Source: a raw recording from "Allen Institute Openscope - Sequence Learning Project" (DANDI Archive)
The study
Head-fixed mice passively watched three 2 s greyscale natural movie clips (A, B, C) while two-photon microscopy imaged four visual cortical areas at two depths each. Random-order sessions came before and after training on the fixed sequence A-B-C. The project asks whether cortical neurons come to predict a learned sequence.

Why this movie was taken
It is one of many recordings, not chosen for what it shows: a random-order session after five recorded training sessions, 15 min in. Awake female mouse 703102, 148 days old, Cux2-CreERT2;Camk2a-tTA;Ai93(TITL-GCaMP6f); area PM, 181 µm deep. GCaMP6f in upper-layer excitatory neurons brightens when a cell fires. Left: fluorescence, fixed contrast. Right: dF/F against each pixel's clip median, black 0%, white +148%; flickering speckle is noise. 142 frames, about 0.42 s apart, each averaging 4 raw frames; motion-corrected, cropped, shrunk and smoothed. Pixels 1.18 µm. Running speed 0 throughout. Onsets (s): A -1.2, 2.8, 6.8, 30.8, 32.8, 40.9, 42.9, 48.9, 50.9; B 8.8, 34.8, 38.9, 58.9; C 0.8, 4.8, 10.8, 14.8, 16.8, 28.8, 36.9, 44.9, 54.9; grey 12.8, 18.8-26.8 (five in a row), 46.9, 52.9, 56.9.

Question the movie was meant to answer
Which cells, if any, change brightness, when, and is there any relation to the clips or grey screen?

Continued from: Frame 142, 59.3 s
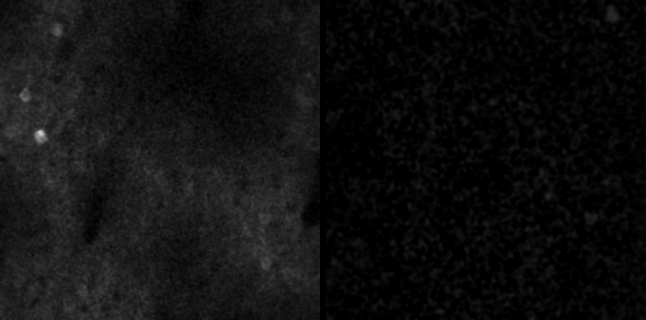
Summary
PM layer 2/3 neurons fire sparsely here, in brief relays in which each cell follows its own moment of a clip. In C, a central neuron led at about 0.6 s, a dim-upper one followed at about 1 s, a left-of-centre one often fired at 1.3-1.8 s, and a lower-right pair marked the clip's end. A's opening raised an upper-right and a lower-left cell and its end a right-hand and lower-edge pair (0.4-42.5 s). In B, a ring-shaped soma right of centre fired in all three full presentations (10.1, 35.8, 40.0 s), its partners in the first and third. Recruitment varied between repeats.

Two left-hand neurons instead fired strong bursts, beginning only in grey. The upper one lit its dendrites at 13.5-14.7, 20.6 and 21.5 s; the lower, steadily bright one at 20.6, 21.9, 22.7 and 27.8 s, and more weakly near 48 s. Calcium left thin dendrites within about a second, while somata stayed bright for several seconds. By 59.3 s almost every cell was near baseline; only an upper-right soma was faintly raised, in early B.

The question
Largely answered for the clips. Some 30-40 cells changed, most only weakly. The central cell fired in seven of nine Cs and the dim-upper one in eight, including after ten seconds of grey (29.4-30.3 s). The late-A pair fired in the first six As and failed in the last three, apart from a weak lower-edge rise. Population patterns were far more alike between repeats of one clip than between clips; none of 5,000 shuffles of the clip labels matched this. Outside the bursting pair, transients were rarer in grey (about 0.4 per second across most of the field) than in clips (0.7-1.5). In a training session six days earlier, a cell in the matching place fired early in all ten Cs.

All five burst episodes began in grey, but not at a fixed time, and two late greys evoked none. C's responses did not need B beforehand. One clip from one random-order session cannot test learned prediction.

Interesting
1. Whole-arbor bursting occurred in just two neurons, sometimes separately. The next day, what look like the same two cells again began bursts only in grey. In the earlier clips-only training session the lower one was steady, but the upper one fired near the end of several As, so it is not exclusive to grey. Release from clip-driven inhibition, or intrinsic bursting, could explain this. Abnormal excitability is possible: the lower cell looks nucleus-filled, which elsewhere accompanies impaired responses (PMC9699699). The epileptiform events reported in some Ai93 mice, including one of seven of this cross, cover large areas of cortex (PMC5604087), unlike two single cells. Test with long grey periods, pupil tracking, cell-attached recording and histology.

2. Dendrites cleared before somata (22.7-23.6, 28.2-30.3 s), and tails were longer after larger bursts. In the lower cell the rise was ring-shaped at 20.6 s but the late tail sat in the soma's core (33-36 s), so nuclear calcium or indicator probably lags. Surface-to-volume ratio and buffering could also contribute. Test with faster unsaturated imaging, evoked spike trains and nucleus-excluded GCaMP.

3. In the seventh C the whole early group was silent, without loss of focus, and other cells fired at 38.3 s; by the ninth C the relay was back. That points to a shared change in state or gaze. Yet in the eighth C the central cell failed while the dim-upper and lower-right cells fired, so cells also vary separately. Test with many repeats, spike inference, noise correlations and eye position.

